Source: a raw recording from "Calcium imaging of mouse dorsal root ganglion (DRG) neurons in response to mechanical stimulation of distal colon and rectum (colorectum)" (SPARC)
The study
The authors keep DRGs connected to the excised colorectum in warm Krebs solution and record how sensory neurons respond to distension, mucosal shear and chemical stimuli applied to the gut, to characterise colorectal afferents and map them across ganglia.

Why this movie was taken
It is one of many recordings of whole ganglia under different stimuli, not selected for its content. It shows the T12 ganglion of a female mouse (15.5 weeks, saline group). VGLUT2 neurons express GCaMP6f (brighter when calcium rises); only a small share are expected to serve the colon. The stimulus, read from the file name, is probably graded colorectal distension (15 to 60 mmHg); onset times are not recorded. Top: widefield fluorescence, reduced in size. Bottom: the same field, aligned and lightly smoothed, showing each spot's rise over its baseline relative to its surroundings (black none, white 4%). It hides field-wide changes; focus shifts, movement or debris can also light it up, and rings or crescents are probably dust. 175 frames over about 35 s (timing inferred from this mouse's other recordings), one in 12 kept, so brief events can be missed. Scale unknown.

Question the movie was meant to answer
Do any neurons in this ganglion change their calcium signal during the recording, and if so which, when and for how long?

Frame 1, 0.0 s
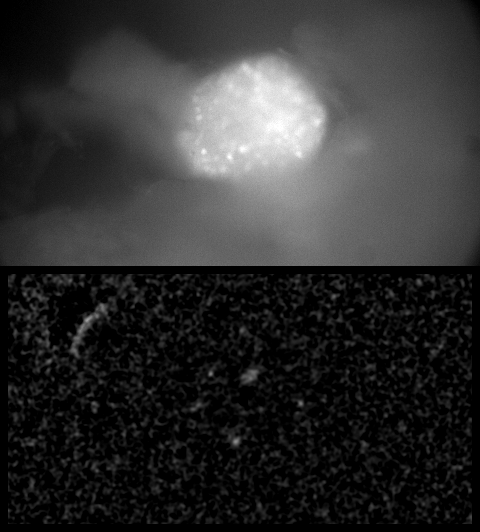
This T12 dorsal root ganglion holds the cell bodies of sensory neurons, each sending one axon branch to the periphery and another to the spinal cord. In colorectal afferents, stretch of the gut wall opens mechanosensitive channels and triggers action potentials. As spikes reach the soma, voltage-gated calcium channels open and GCaMP6f brightens within a fraction of a second, then returns to baseline in about 1 to 2 s in DRG somata (PMC6513768). Distension should therefore pick out a few scattered somata, since most neurons here serve skin, muscle or other viscera.

The ganglion glows as a compact oval, with individual VGLUT2 neurons resolved mainly along its lower and side margins; deeper cells blur together. Steady brightness may reflect reporter level, depth or resting calcium, so the brightest cells need not be active: those along the lower margin show no clear matching rise. A spot at the lower edge and a broader patch near the centre stand clearly above baseline, and weaker compact spots lie toward both sides. Ongoing activity could explain them, though one frame, noisier than most, cannot distinguish this from focus or baseline offsets. The arc lies outside the ganglion, over the dim edge of adjoining tissue, and is probably movement or dust rather than neuronal calcium.

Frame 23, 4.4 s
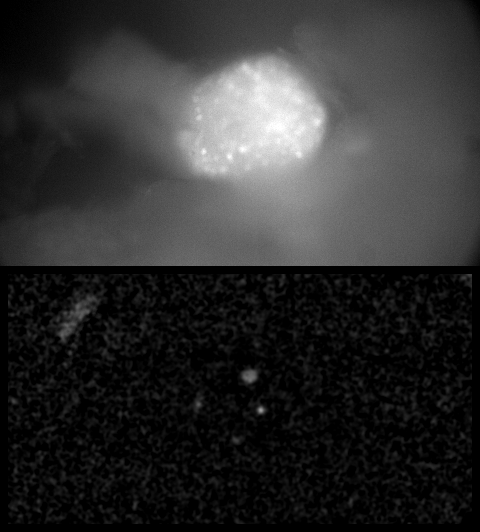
One neuron in the lower-central ganglion switches to sustained activity: its GCaMP6f signal is barely detectable at the start, faint by 0.8 s, clear by about 2 s, peaks near 3.2 s and is still raised at 4.4 s. Because a single spike's transient fades within a second or two, this plateau suggests repeated firing, with calcium entry keeping pace with clearance. The compact, fixed spot argues for a soma, or the part of one in focus. A slowly adapting colorectal afferent would fit, but without a stimulus time, spontaneous firing fits too.

A second neuron, just inside the side margin, behaves differently: its calcium rises within 0.4 s, peaks near 0.6 s and is gone by 1.4 s. That shape, followed over several frames, is what one spike or a short burst should leave.

The central patch stays raised and becomes rounder, favouring a single, perhaps deeper soma already active at the start, though a baseline offset remains possible. The lower-edge spot weakens slowly, and a soma toward the opposite side, raised at the start, returns to near baseline by about 2.5 s. A weaker spot at the side margin stays modestly raised. Most neurons show no local rise. The arc outside the ganglion broadens and shifts, supporting a non-neuronal origin.

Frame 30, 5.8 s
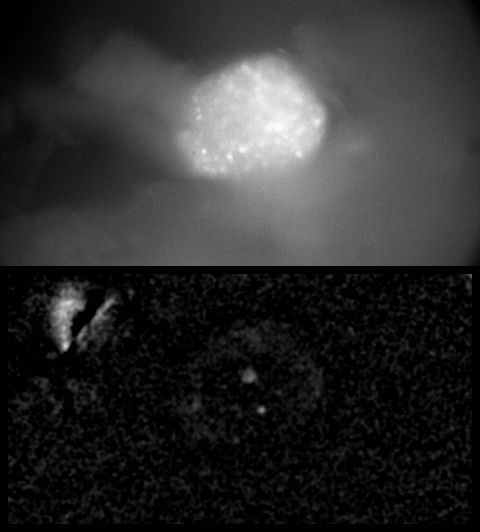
The two central neurons hold raised calcium through this interval, and no new neuron clearly joins them. The lower-central soma dips slightly around 5.2 s but stays above baseline, so its elevation now exceeds 3 s. That strengthens the case for repeated firing with a varying rate. The broader central soma changes little. A third possible cell, at the side margin, holds a weak rise throughout, strongest around 4.8 to 5.2 s, so it is becoming more credible.

From about 5.2 s, the whole field dims: the ganglion loses about 2.5% of its brightness and the dim tissue around it about 4%. The drop in light is similar over most of the field, in and out of the ganglion, which fits lost background light better than a fall in calcium or weaker excitation. Removing an even background raises contrast at the ganglion's edge, so it probably accounts for the faint haze that follows the rim without picking out somata. Many neurons firing together would brighten the ganglion, not dim it. Tissue outside the ganglion separately begins to show paired bright and dark bands by 5.8 s, as displaced edges would.

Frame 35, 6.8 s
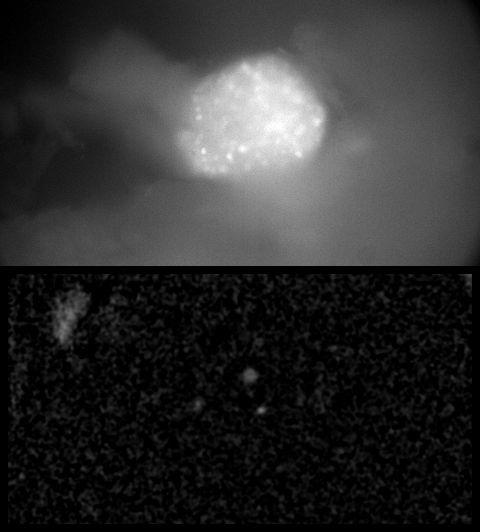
The candidate neurons keep their raised signals as the background light recovers and the tissue moves, which helps separate calcium from both. The field returns to its earlier brightness between 5.8 and 6.4 s, and the rim haze goes with it, as expected if lost background light had caused it. The paired bands outside the ganglion peak near 6.0 s and fade to 6.8 s, but the ganglion itself makes a small lasting step at about the same time, so the preparation moves to a new position rather than settling back.

The broader central soma stays raised throughout. The lower-central soma also remains above baseline, slightly weaker toward 6.8 s; its firing may have slowed, or the cell may have shifted a little in focus. As the haze clears, the spot at the side margin shows again as a compact patch and holds to 6.8 s. It is now a more credible third neuron with weak, sustained calcium, though a leftover alignment or focus offset could look similar. No wider recruitment is visible.

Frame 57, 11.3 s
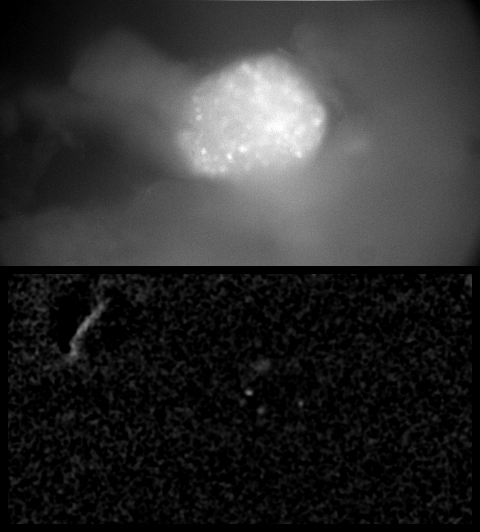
One neuron becomes active and another resumes between 6.8 and 8 s as the broader central neuron begins to quiet. The first is a compact soma just beside that central cell. The other lies toward the opposite side of the ganglion from the side-margin spot, where a signal present at the start of the recording had faded by about 2.5 s. Both hold raised GCaMP6f to 11.3 s, though weaker by then. Almost 4 s of elevation again suggests repeated firing. Their near-simultaneous onset could reflect a shared input such as a distension step, but that is a guess without stimulus times.

The neuron just inside the side margin produces a second brief transient, rising at 8.2 s, peaking at 8.4 s and gone by about 9.1 s. It repeats the shape seen at 0.6 s in the same place, so one spike or a short burst is likely. The weak, sustained spot beside it, right at the margin, is a separate site and fades between 7 and 9 s.

The central soma fades slowly, to about half by 9.9 s and near baseline by 11 s, perhaps as firing slowed; the faint patch at 11.3 s is slightly displaced and may not be the same cell. A focus change could also exchange one set of somata for another, although the lower-central neuron stays raised in place, dimming only late.

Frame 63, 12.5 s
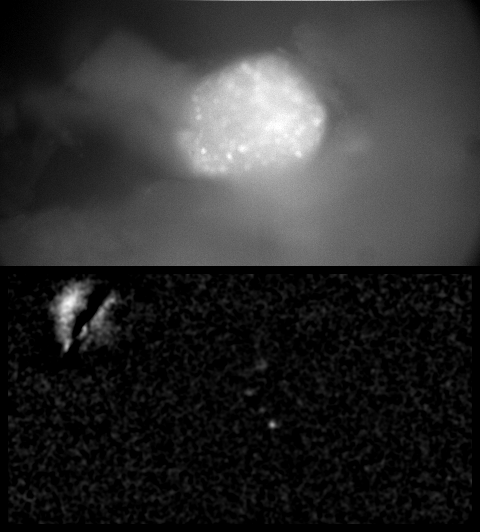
A new neuron near the ganglion's lower margin probably begins firing: its GCaMP6f signal is at most faint at 12.1 s, clear by 12.3 s and the strongest in the ganglion at 12.5 s. A rise over a few tenths of a second in one compact spot fits calcium entry during a spike burst, but whether it lasts is not yet known.

The neurons active earlier are quieting. The one raised opposite the side-margin spot weakens to a trace by about 12 s, and the one beside the central cell falls to less than half its peak before steadying at 12.5 s, so both were raised for roughly 4 to 5 s. The lower-central soma briefly strengthens until about 11.9 s, then fades. Slower firing or adaptation could explain this. A faint displaced patch above the central cell persists.

The ganglion and the tissue outside it both shift from about 12.3 s, as the new cell brightens. A focus change could therefore contribute, though no rim haze appears and no other cell brightens as strongly. Distension could cause both, but that is a guess.

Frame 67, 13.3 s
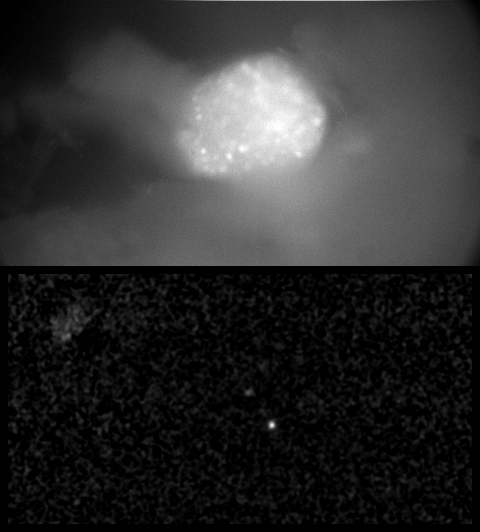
The newly recruited neuron near the lower margin keeps accumulating calcium. Its GCaMP6f signal holds between 12.5 and 12.9 s, then strengthens to its highest level yet at 13.3 s. A single spike's transient should be decaying a second after onset, so this continued climb suggests repeated firing, with calcium entering faster than pumps and buffers remove it.

Movement is a weaker explanation, but not excluded. The displacement of the outside tissue peaks near 12.7 s and has almost reversed by 13.3 s while the neuron brightens in place. The ganglion itself, however, stays at its new position. A sideways step this small should change the local signal at this soma by only a few tenths of a percent, far less than the rise, and the ganglion keeps its sharpness. A slight change in depth could still contribute. The movement may also mark a gut contraction or pressure change that excited this cell, but that remains a guess.

The soma beside the early central cell brightens again until about 12.9 s and is still raised at 13.3 s, while the lower-central neuron falls to a trace, near the end of its long elevation. The displaced central patch also weakens. No other neuron clearly joins.

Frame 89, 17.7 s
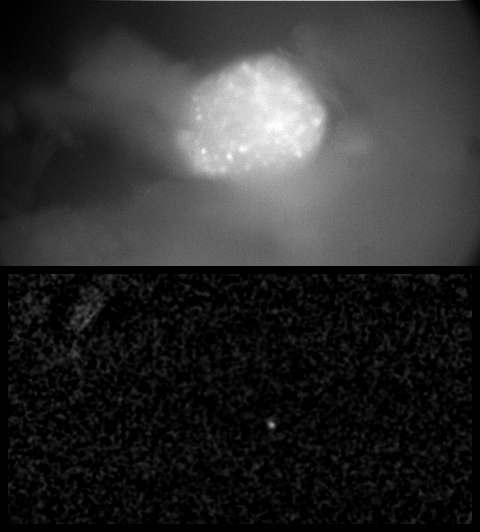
The neuron near the lower margin sustains its response, then begins to wind down. Its GCaMP6f signal stays high to about 15.5 s, weakens from 16.3 s and remains above baseline at 17.7 s, more than 5 s after onset. The decline spans about 2 s, so firing probably slowed rather than stopped, perhaps through adaptation or easing of the stimulus. The ganglion stays near its displaced position during the plateau and starts to drift back as the cell dims, so a small change in focus could share in the decline.

The neuron just inside the side margin produces a third brief transient: it rises at 13.9 s, peaks at 14.1 s and is gone within about a second. It has the same place and shape as those at 0.6 and 8.4 s, without a matching jump in the ganglion's position, so one spike or a short burst is the likeliest cause.

The lower-central neuron is undetectable by 13.9 s, ending its long elevation, and the soma beside the early central cell follows by about 14.7 s. The weak, diffuse patch first seen above the central cell near 10 s returns from 14.3 to 17 s and is almost lost by 17.7 s, perhaps a deeper cell firing modestly. By the end, only the lower-margin neuron is clearly active.

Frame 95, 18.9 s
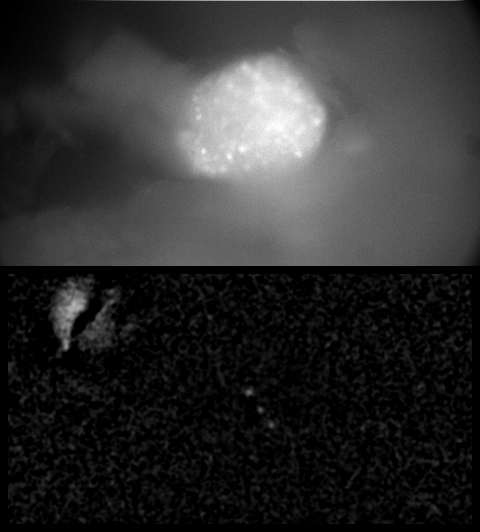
Two earlier neurons probably resume firing while the lower-margin cell keeps winding down. A compact central soma shows a GCaMP6f rise by 17.9 s, is clear by 18.1 s and holds to 18.9 s; it occupies the same place as the cell beside the early central patch that was active from about 7 to 14 s. A second, between it and the lower-margin cell, is faint at 17.9 s and a little clearer by 18.7 s. It lies where the lower-central neuron went quiet by 13.9 s, so this is probably renewed firing of that cell. About a second of maintained signal in each favours several spikes over one. Their onsets are nearly together, which could reflect a shared input, but that is a guess.

The tissue outside the ganglion starts to shift as these neurons brighten, so a small focus change cannot be excluded. Yet that displacement changes form at 18.7 s and is strongest at 18.9 s, while all three somata stay fixed without matching jumps, which favours calcium. The lower-margin neuron is weaker but has now been raised for more than 6 s.

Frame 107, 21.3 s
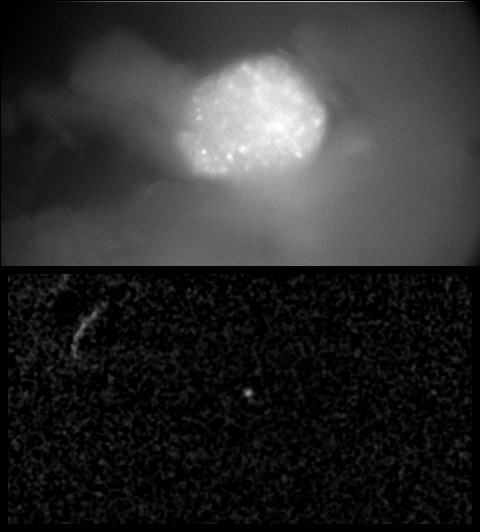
The central neuron becomes the only clearly active cell, and its calcium is maintained or still building. After a dip at 19.3 s, its GCaMP6f signal recovers by 19.7 s and, with small fluctuations, is stronger at 21.3 s than at 18.9 s, more than 3 s after onset. That points to repeated firing.

The lower-margin neuron is weak at 19.3 s and a trace from 19.7 s, ending about 7 s of elevation. The lower-central soma between them fades in parallel, so its renewed response lasted about 2 s. A few spikes could explain this, as could a small focus change. A very faint rise near a resting-bright cell at the lower margin from about 20.5 s is too weak to call.

Tissue displacement outside the ganglion peaks at 19.3 to 19.7 s, then largely subsides by 20.5 s. The two lost somata do not return as the tissue settles, which favours a real fall in calcium. The central cell's dip may be partly movement, but its strong signal after settling supports firing. One neuron outlasting its neighbours suggests differing adaptation or separate inputs, though this is a guess.

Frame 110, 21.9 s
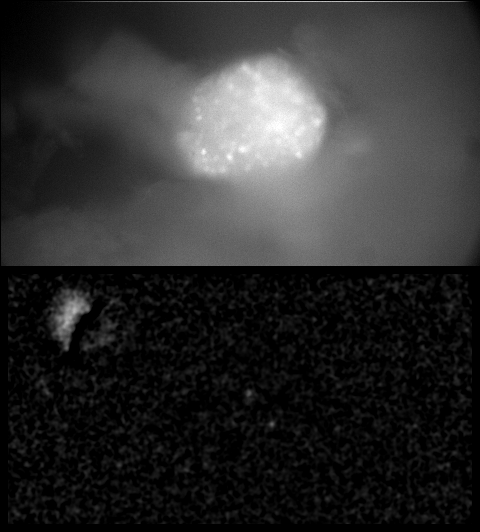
The central neuron's calcium probably begins to fall. Its GCaMP6f signal is strong at 21.3 and 21.5 s, weaker at 21.7 s and close to half at 21.9 s, though still above baseline. A drop over about 0.4 s is fast enough for calcium being cleared once spikes slow or pause, after nearly 4 s of elevation. At 21.9 s a second compact spot is clear nearer the ganglion's lower margin, having started to rise at 21.7 s. It sits in the same place as the lower-margin neuron that was active from 12.3 to about 19.5 s, so that cell is probably firing again, though the rise is too new to show whether it will last.

The neighbouring tissue moves at the same time: its residual arc breaks up by 21.7 s, and a large displacement with paired bright and dark areas appears by 21.9 s. Because one soma dims and another brightens just as this happens, a small focus or position shift could explain both. Whether the central neuron recovers as the tissue settles will help separate slower firing from movement.

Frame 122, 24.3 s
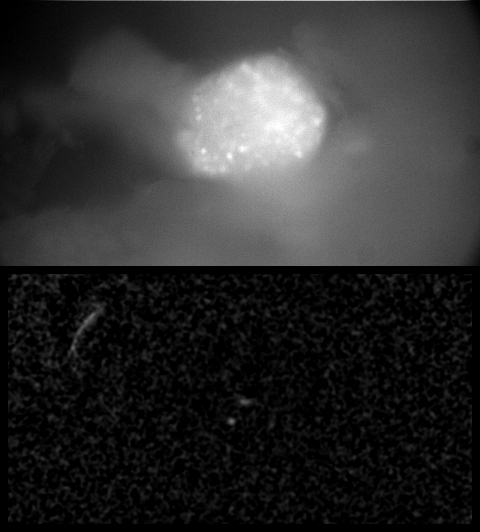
Activity passes from the central neuron to at least one other cell. A compact soma toward the lower margin shows a clear GCaMP6f rise by 22.7 s, strengthens by 23.5 s and stays raised at 24.3 s. It lies at or near one of the cells that is bright at rest, where a small focus change could mimic a rise, but its signal outlasts the tissue displacement, which favours repeated firing.

The earlier lower-margin neuron, which resumed at 21.9 s, is strongest at 22.1 to 22.3 s, weakens slowly from 23.3 s and is only faint at 24.3 s, more than 2 s in all. Its renewed onset coincides with the displacement, so movement could still contribute.

The neuron just inside the side margin gives a fourth brief transient, rising at 22.7 s, peaking at 22.9 s and spent by about 23.3 s. Its place and shape match the earlier ones, so a spike or short burst is likely even though the tissue is moving.

The central neuron stays weak to 23.3 s, then is lost. The later signal is slightly displaced, probably an adjacent cell. Since the original spot does not recover as the tissue settles by 24.3 s, slower firing and calcium clearance now look likelier than movement.

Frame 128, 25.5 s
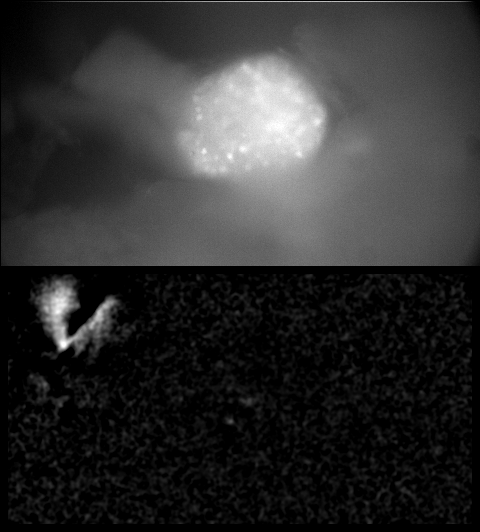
Both remaining active neurons are winding down, and no new one clearly joins them. The soma near the lower margin peaks at about 24.8 s, then falls to a little over half of that by 25.5 s, nearly 3 s after its rise was first seen. The cell beside the former central neuron is steady to about 24.9 s, then dims and blurs to roughly half. The last faint signal of the earlier lower-margin neuron disappears by about 25.3 s. Slower firing would let pumps and exchangers clear calcium at roughly this pace, perhaps as the cells adapt or the stimulus eases.

The neighbouring tissue is nearly still at 25.1 s, then shifts abruptly from 25.3 s and strongly by 25.5 s. Both cells begin to dim just before this, which favours a real fall in calcium. Most of the lower-margin cell's loss comes as the tissue moves, and because it sits on a cell that is bright at rest, a small focus or position change could account for part of it.

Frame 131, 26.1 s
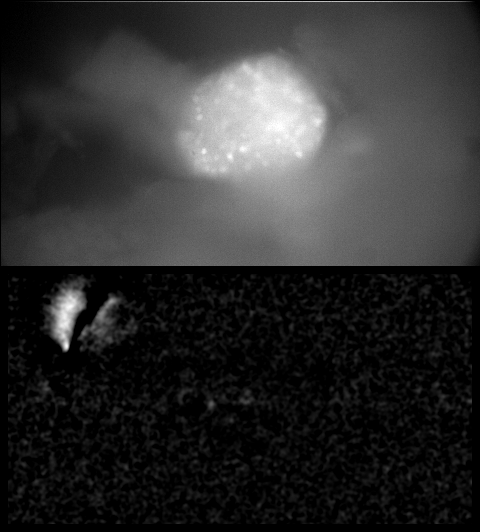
The two neurons that were winding down hold a low calcium level for a while rather than falling straight to rest, and a familiar cell fires again at the end. The lower-margin soma stays at a weak but fixed GCaMP6f signal to 25.9 s and is barely detectable at 26.1 s. The central patch also persists faintly. Occasional spikes or slow calcium clearance could maintain such levels.

At 26.1 s a compact spot stands out between the lower-margin soma and the ganglion's side margin, after a faint start at 25.9 s. It lies where the brief transients at 0.6, 8.4, 14.1 and 22.9 s arose, so the same neuron is probably starting a fifth. A faint ring appears beside it in the same frame, and the neighbouring tissue looks slightly softer, so a focus change may add to it. The tissue displacement outside peaks near 25.7 s and only partly eases, without matching swings in the two older cells.

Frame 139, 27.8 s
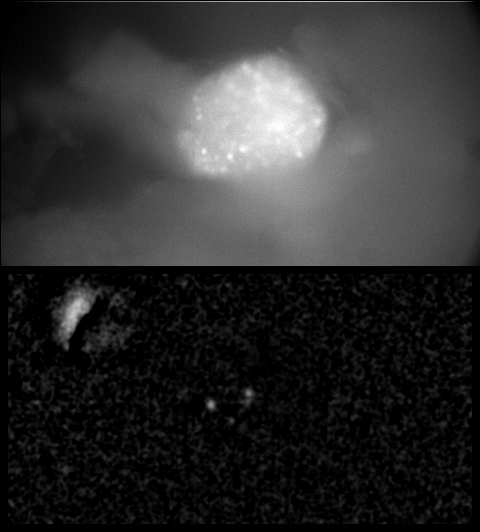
The intermittently firing neuron near the side margin quickens, and the central neuron resumes, while the neighbouring tissue relaxes. The side neuron's fifth brief transient peaks at 26.4 s and fades to near baseline by 27.0 s; a sixth, larger one rises from 27.4 s and peaks at 27.8 s. Only about 1.5 s now separates them, against 6 to 9 s earlier, so its firing rate has probably risen. The ring beside it remains at 27.0 to 27.2 s when the soma is dark, and is essentially gone when the soma is brightest, so the two do not rise together.

The central soma sharpens by 26.8 s and holds to 27.8 s, in the same place as its earlier episodes, suggesting renewed repeated firing. The lower-margin soma is lost by 26.4 s and returns weakly from about 27.0 s.

The tissue displacement persists to 27.2 s and then eases. The central cell rises before this, which favours calcium. The side neuron's return coincides with the easing, but transients of the same shape also came when the tissue was steady, so firing is the better explanation.

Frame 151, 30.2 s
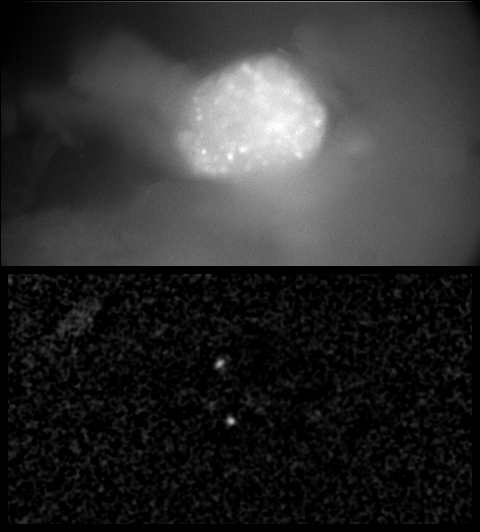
Two neurons build sustained calcium while the side neuron keeps pulsing. The lower-margin soma, weakly raised at 27.8 s, is clear by 28.2 s and stays strong to 30.2 s. A second soma in the upper half of the ganglion, barely evident at 27.8 s, emerges by about 28.6 s and climbs to a bright plateau from 29.4 s. Elevations of 1.5 to 2 s without decay suggest repeated firing in both.

The soma toward the side margin decays from its 27.8 s peak to near baseline by 29.0 s, then gives a seventh transient that peaks at 29.6 s and has largely faded by 30.2 s. The interval of about 1.8 s and the near-complete decay between peaks fit single spikes or short bursts, whereas the smooth plateaus of the other two fit spikes too close together to resolve. The central soma fades from 28.6 s to near baseline by 30.2 s; a weak signal at 28.6 to 29.8 s sits at the lower-central neuron, perhaps another brief return.

Tissue displacement outside decays steadily throughout, so it does not explain the pulsing. Settling focus could still contribute to the two sustained rises. The staggered timing resembles separate firing more than one shared drive, though this is a guess.

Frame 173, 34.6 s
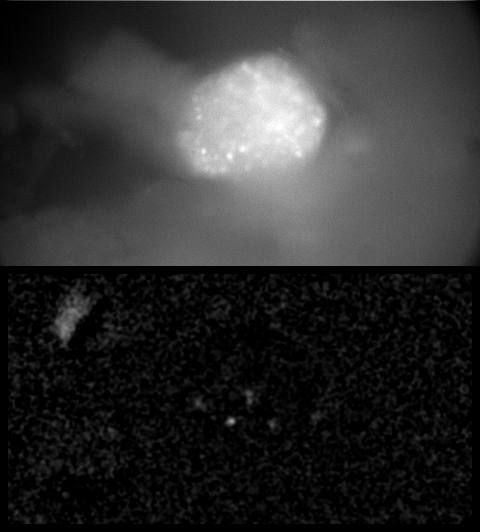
More neurons are raised together here than at most earlier times, although most are weak, and the upper soma drops out. That upper cell declines from its plateau after 30.8 s and is lost by about 33.2 s, probably as firing slows and calcium is cleared. The lower-margin soma dips around 32.4 to 33.6 s but stays raised to 34.6 s, over 6 s in all, as repeated firing would maintain.

The intermittently firing neuron near one side margin gives an eighth and ninth transient, peaking at 31.4 and about 32.9 s, then falls silent to 34.6 s. Its close neighbour, right at the margin, develops a smoother rise from about 31.5 s that lasts to 34.6 s, and a soma toward the opposite side is raised mainly from 31 to 33.6 s. The lower-margin neuron that had been active from 12.3 s returns, peaking near 33.8 s, when a small spot at the upper margin also rises. The central soma strengthens at 34.6 s.

The ganglion steps near 31 s and the outside tissue shifts, most at about 32 s, so focus may contribute to the sustained rises. That displacement changes form by 33.2 s while several cells stay raised, favouring calcium. The overlap makes a partly shared drive more plausible than I suggested, though distension remains a guess.

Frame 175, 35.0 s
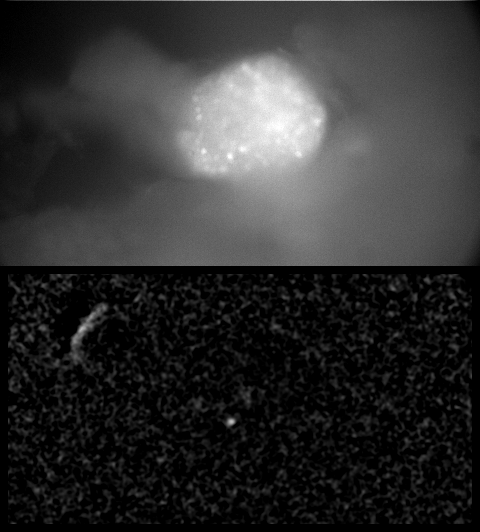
The lower-margin neuron ends the recording as the strongest active cell: its GCaMP6f signal stays compact and even rises slightly through 35.0 s, about 7 s after it became clear. Repeated firing probably still maintains its calcium, so its response has no visible end here. It overlies a cell that is bright at rest, so slight focus drift may add to the signal.

The weaker cells do not all fall silent together. The soma beyond the lower-margin cell, the one first recruited at 12.3 s, halves between 34.6 and 35.0 s. The central soma declines modestly, while the cell at the opposite side margin keeps its weak rise, although a grainier background in the last frame makes both look like haze. The neuron that fired brief transients stays quiet. The neighbouring tissue changes its displacement over the same 0.4 s, so movement may explain part of these small changes. Separate endings make the shared drive I favoured at 34.6 s less secure, and the persistence of the lower-margin cell through the tissue movement supports real calcium there.

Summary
DRG neurons carry spikes from peripheral tissue toward the spinal cord. When spikes reach the soma, calcium enters through voltage-gated channels and GCaMP6f brightens; in DRG somata a single spike's signal clears in about 1 to 2 s (PMC6513768). A few scattered somata in this T12 ganglion showed small local rises, at most about 4%, while most neurons showed none. They behaved in two ways. One neuron just inside a side margin fired nine brief transients, each about 0.6 to 0.9 s wide, at 0.6, 8.4, 14.1, 22.9, 26.4, 27.8, 29.6, 31.4 and 32.8 s, quickening after 26 s. Others rose and fell smoothly over seconds, often more than once: a lower-central soma from about 1 to 13 s, with brief weak returns; a central soma near 7 to 14 s, 18 to 23 s and 26 to 30 s; a lower-margin soma from 12.3 to about 19.5 s, 21.9 to 25 s and weakly near 33.8 s; an upper soma from 28.6 to 33 s; and a second lower-margin soma from about 22.7 to 26 s and 28 s to the end. No ganglion-wide recruitment appeared. A dip in brightness across the whole field at 5.2 to 6.2 s was probably a change of background light, not calcium.

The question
Yes, probably: some neurons changed their calcium signal, for about a second in the pulsing cell and mostly 2 to 7 s in the others, with one raised for about 12 s. The best evidence is the pulsing cell, because its transients have the speed expected of spikes, recur in one place and often came without movement. The slow rises are compact and local, and small sideways shifts cannot produce most of them, but slow focus change is harder to exclude. The lower-margin rise at 12.3 s began as the ganglion stepped to a new position and faded as it drifted back, and the last lower-margin cell overlies a soma that is bright at rest. Repeated firing is therefore inferred for these, not resolved. Stimulus times are missing, so the movie cannot show that any cell is a colorectal afferent or responds to distension. The pulsing site was active in each of three other recordings of this ganglion examined, and several of the slow sites were active during a shear-flow recording, so their activity is not specific to distension.

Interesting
1. The pulsing neuron may be spontaneously active. Similar transients occurred at its site in one shear recording (eight) and in two probable distension recordings (five and two). Its quickening after 26 s could be a stronger stimulus or an ordinary run, since runs at 1.5 to 2 s intervals also occurred under shear. I am fairly confident the signal is neuronal, but not of its cause. Full-rate traces aligned to pressure, and recordings without stimulus, would test this.

2. Neighbouring tissue moved strongly near 6, 12.7, 19.5 and 25.7 s and weakly near 32 s, roughly every 6 to 7 s, with other shifts between. Gut contractions, perfusion or stimulus steps could produce this; an earlier study of a similar preparation used 5 s distension steps (PMC6513768). One other probable distension recording showed a similar interval and two other recordings did not, so confidence is low. Movement traces with the pump stopped or contractions blocked would help.

3. Smooth plateaus and brief transients coexist. The plateaus may be firing too fast for single transients to be resolved, or slower calcium changes without spikes, or focus. I am unsure. Full-rate data, nerve block with lidocaine and retrograde labelling from the colon would distinguish them and identify colonic cells.

